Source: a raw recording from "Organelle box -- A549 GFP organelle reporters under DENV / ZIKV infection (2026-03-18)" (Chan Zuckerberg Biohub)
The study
Live A549 human lung adenocarcinoma cells, each well carrying one GFP-tagged organelle marker (six in all), were imaged in 3D every 6 h on a spinning-disk confocal: two uninfected wells, one Dengue-infected and one Zika-infected. For this marker there are 9 Zika, 8 Dengue and 16 uninfected fields.

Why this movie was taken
It is one field of Zika well D2, from a collection made to record organelles over time with and without virus; it was not chosen for what it shows. Left: GFP-TOMM70 (mitochondrial outer membrane), maximum projection that may not span the whole cell depth, gamma 0.7, fixed contrast; the brightest parts can saturate. Right: label-free phase, one plane, reconstructed from brightfield. 0.353 µm per pixel. Four frames, at 0, 6, 12 and 18 h after the first; filming began a few hours after virus was added, exact delay and dose not given. No channel reports which cells are infected. Cells can move, divide or detach unseen between frames. Bleaching, drift and focus are uncorrected. Fields of one well may overlap and are not independent replicates.

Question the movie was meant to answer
Do the distribution, shape or brightness of the mitochondrial marker, or the number and appearance of the cells, change over 18 h in a Zika-exposed well, and does any change differ from uninfected wells?

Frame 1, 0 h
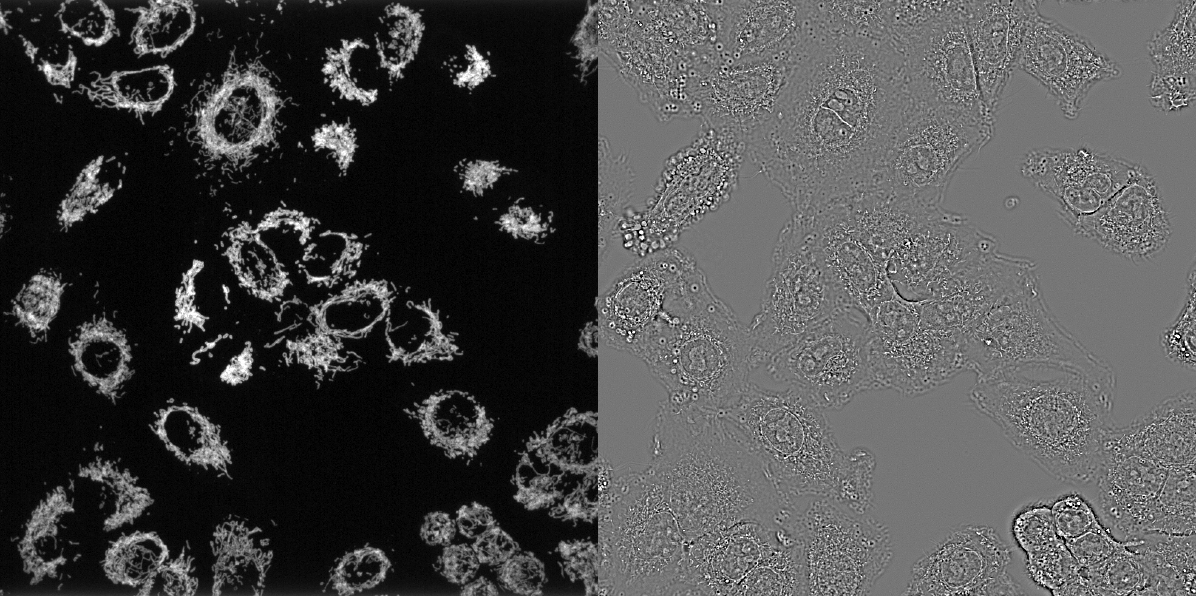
These A549 cells carry GFP on TOMM70, an outer-membrane receptor that passes precursor proteins to the TOM import pore, so the signal maps the mitochondria. Fusion, fission and transport along microtubules normally keep this network remodelling. In other work TOMM70 also supports MAVS antiviral signalling, and Zika replicates on ER membranes, which contact mitochondria. The experiment asks whether exposure to the virus alters mitochondrial arrangement or cell survival; nothing here marks infected cells.

A few hours after virus was added, most cells are attached and well spread, and their mitochondria are still largely tubular. In many, the tubules ring the nucleus, with some crossing above or below it in the projection, while phase shows thin cytoplasm reaching far beyond them. The arrangement already varies: some cells gather mitochondria into a dense clump or crescent on one side of the nucleus, including both members of a touching pair, possibly recent daughters. Short pieces lie among longer tubules. One spread-out island contrasts with a tight cluster of small, rounded cells near the lower edge, and an elongated cell is packed with granules and edged with vesicle-like bodies, perhaps stressed. This diversity is the starting point, and cannot be assigned to Zika without the uninfected wells.

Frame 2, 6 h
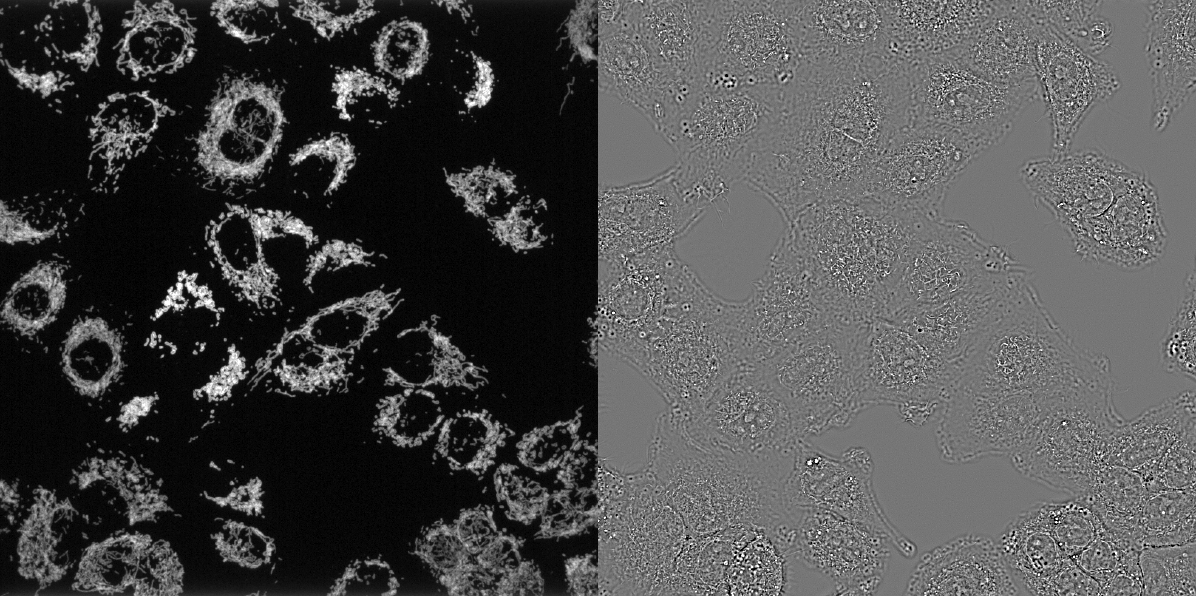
Part of the population is changing its mitochondrial shape while its neighbours are not. In a few spread cells of the central island, the one-sided clumps of mitochondria now consist of short, rounded pieces, several with dark centres. Because TOMM70 outlines the outer membrane, these are probably swollen spheres or looped tubules. Fission outpacing fusion, or swelling from lost membrane potential or calcium stress, could produce them. Nearby cells keep tubular rings around the nucleus, so a change affecting the whole well is less likely. Other studies of Zika report both fragmentation and elongation, depending on the cell type; infection is possible here but unproven.

Survival shows no obvious collapse. The rounded cluster near the lower edge has flattened, so those cells were probably re-spreading rather than dying. Two similar adjacent cells beside the island may be daughters of an unseen division. The elongated granular cell has left its place, but migration and detachment cannot be distinguished.

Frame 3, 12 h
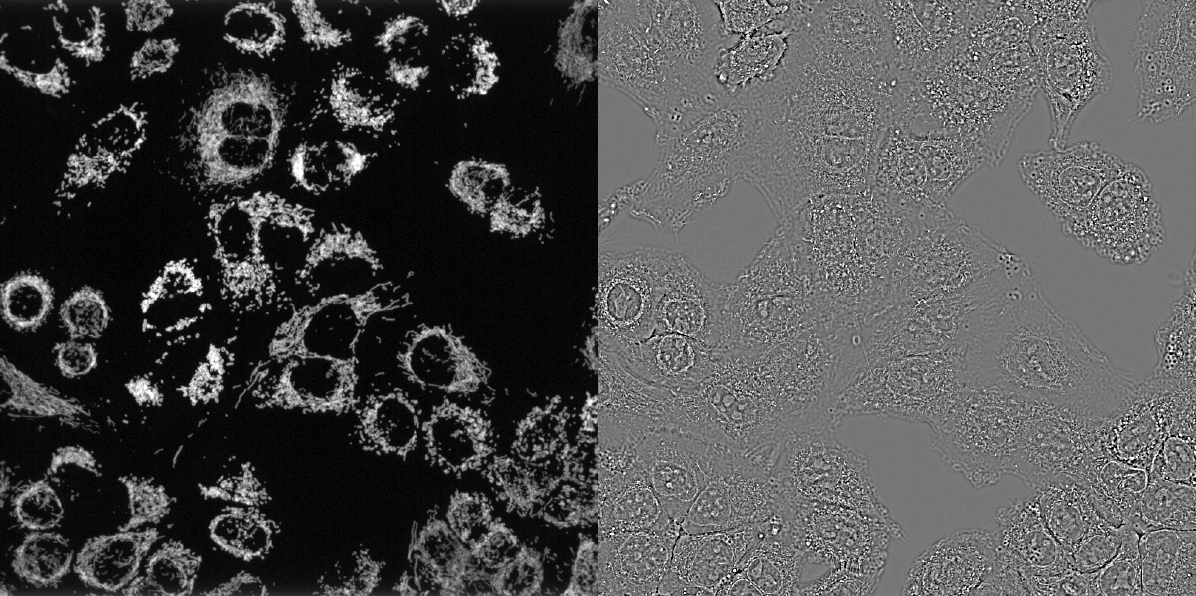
Mitochondrial fragmentation is spreading to more cells, but still unevenly. In the island, a cell pair that held partly connected tubules at 6 h now has mostly short rods and dots, and a spread cell at the edge of a neighbouring gap has also lost longer tubules. Fission is probably outpacing fusion there. Short, separate fragments now make up about 12% of the mitochondrial area, up from about 8% at 0 h, against 9–10% in three uninfected fields at this time. The cells with swollen or ring-like mitochondria keep them, yet remain attached; one now distributes them around more of its nucleus. That state has therefore lasted at least 6 h without visible death.

Meanwhile, a large neighbour with two nuclear voids, probably binucleate, keeps a dense network with thin tubules over its nuclei, and the elongated cells keep long filaments, arguing against uniform damage.

Cells are also dividing. Beside the binucleate cell, one cell with a mitochondrial crescent has become two touching cells, each with its own nucleus and with mitochondria mostly on the outer sides. A ring-bearing cell nearby has probably done the same. At the left, one of two cells has apparently given two smaller, rounded daughters. Their short mitochondria could reflect mitosis, when cells normally fragment the network, so division can mimic a viral effect; but divisions also occur without virus, and the island pair fragmented without an obvious one.

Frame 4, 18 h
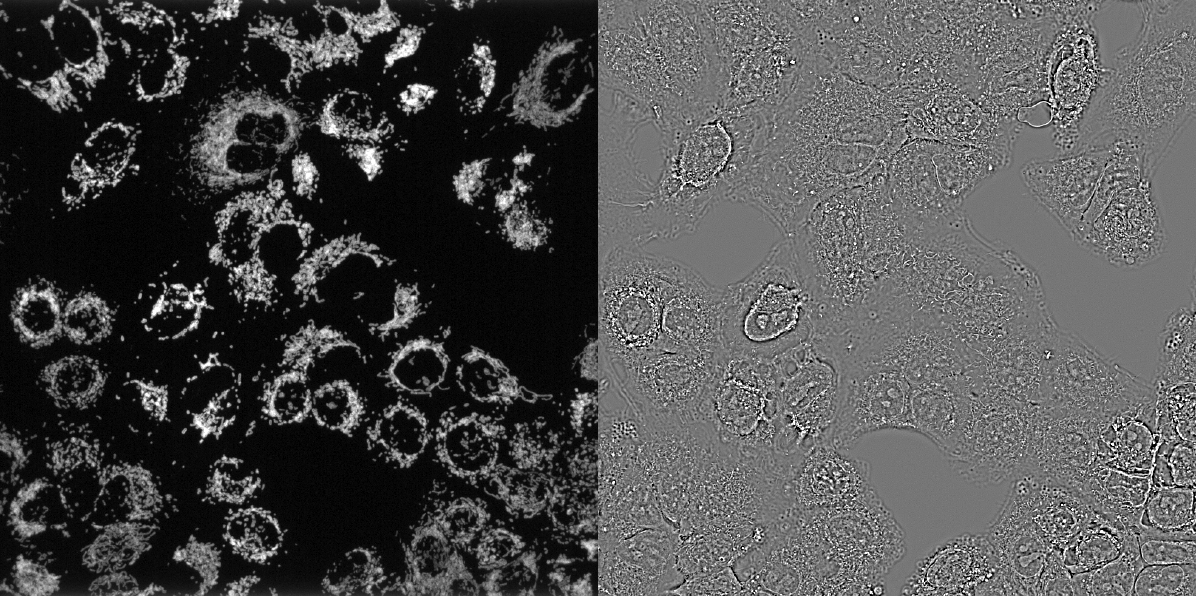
The swollen-mitochondria cells now look injured, while cells elsewhere keep dividing and holding networks. All three island cells that carried swollen or densely packed mitochondria at 12 h have changed: their mitochondria are sparser, thin or knotted pieces, and phase shows sharp margins. In one, a hard-edged body surrounds the nucleus. Perinuclear thickening, partial rounding or early injury is likelier than completed death, because cytoplasm and nucleoli remain. A cell that held short rods has a similar outline, as does one beside a bleb-like vesicle. Uninfected cells can also be sharply edged, so this is not specific to Zika.

The two dense mitochondrial caps in the upper island belong to the pair of sister cells seen at 12 h, with a boundary between their nuclei, so they probably reflect polarity after division. The former touching pair on the right now has two boundaries and apparently three compartments, so its separate clumps may follow another division or an incoming neighbour. Crescents and compact masses are also common in uninfected fields at this time.

Short, separate fragments have risen to about 14% of mitochondrial area, against 9–11% in three uninfected fields. The binucleate cell still keeps fine tubules. The three left-hand cells have spread, supporting recent division, and a small touching pair low in the island is probably new daughters. Cells therefore survive overall, with no general loss of marker; fragmentation exceeds the controls, but clumping does not point to Zika.

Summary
TOMM70 sits in the mitochondrial outer membrane and helps receive imported proteins, so its signal traces a network shaped by fission, fusion and transport. At 0 h most cells held tubules around the nucleus, although a few already had one-sided clumps. By 6 h mitochondria in some island cells were short and rounded, some with dark centres, probably swollen or looped. Neighbours kept tubules, and the tight cluster near the lower edge had flattened. By 12 h fragmentation had reached more cells, and several cells had divided unseen, two of them leaving touching daughters with mitochondria on their outer sides. By 18 h all three island cells that had carried swollen or densely packed mitochondria held sparse, knotted pieces and had sharp margins in phase, perhaps early injury. A large, probably binucleate cell kept fine tubules. Most cells stayed attached and the field filled further, from roughly 40 cells to about 60 by eye, so proliferation continued despite uneven mitochondrial remodelling.

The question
Shape changed, and more than in the uninfected fields checked. Short, separate fragments rose from about 8% to 14% of mitochondrial area. Two other fields of this Zika well rose similarly, to 12–13%, while three fields from two uninfected wells stayed at 8–11% throughout. The size of the difference depends on the threshold, and the strictest setting did not separate the wells. Filamentous cells persisted. Distribution gives no clear difference: crescents, caps and compact masses are common in uninfected fields too, and some caps here belong to new daughters. Marker brightness within mitochondria stayed nearly constant, with saturation and bleaching uncorrected. Cell number rose and cell cover grew from about 78% to 90% of the field, against 64–72% to 82–96% in the uninfected fields. Sharp margins and a bleb-like vesicle at 18 h suggest limited stress, but uninfected cells can also be sharply edged. Zika can fragment mitochondria in other human cells [PMC7381349], so the virus is a plausible cause. It remains unproven, because there is only one Zika well, infected cells are unmarked, and a well-to-well difference could do the same.

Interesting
1. Swollen mitochondria may precede injury. Three neighbouring cells with rounded or densely packed mitochondria at 6–12 h all had knotted pieces and sharp phase margins at 18 h. Low to moderate confidence: three adjacent cells, with identity inferred across gaps, and another cell gained a sharp margin after holding only short rods. Test with frequent imaging of membrane potential and a death dye, then viral-antigen staining.

2. Mitochondria may be excluded from one side of the nucleus. Some cells show crescents or caps, and a broad arc in the island at 18 h borders a large area where phase shows coarse texture, with another clump on its far side. In other work Zika gathers ER into large perinuclear replication sites [PMC10754076], which could displace mitochondria. However, crescents existed at 0 h and in uninfected wells, and opposed clumps can mark sister cells. Moderate confidence in the pattern, low in a viral cause. Test with ER, nuclear and dsRNA labels, alongside uninfected cells.

3. The probably binucleate cell largely escapes fragmentation. Phase shows a boundary between two nuclei already at 0 h, a mitochondrial band separates them from 6 h, and fine tubules persist to 18 h. It may be uninfected, or ploidy may alter dynamics. Moderate confidence in binucleation, low in resistance. Test by staining DNA and viral antigen across many binucleate cells.

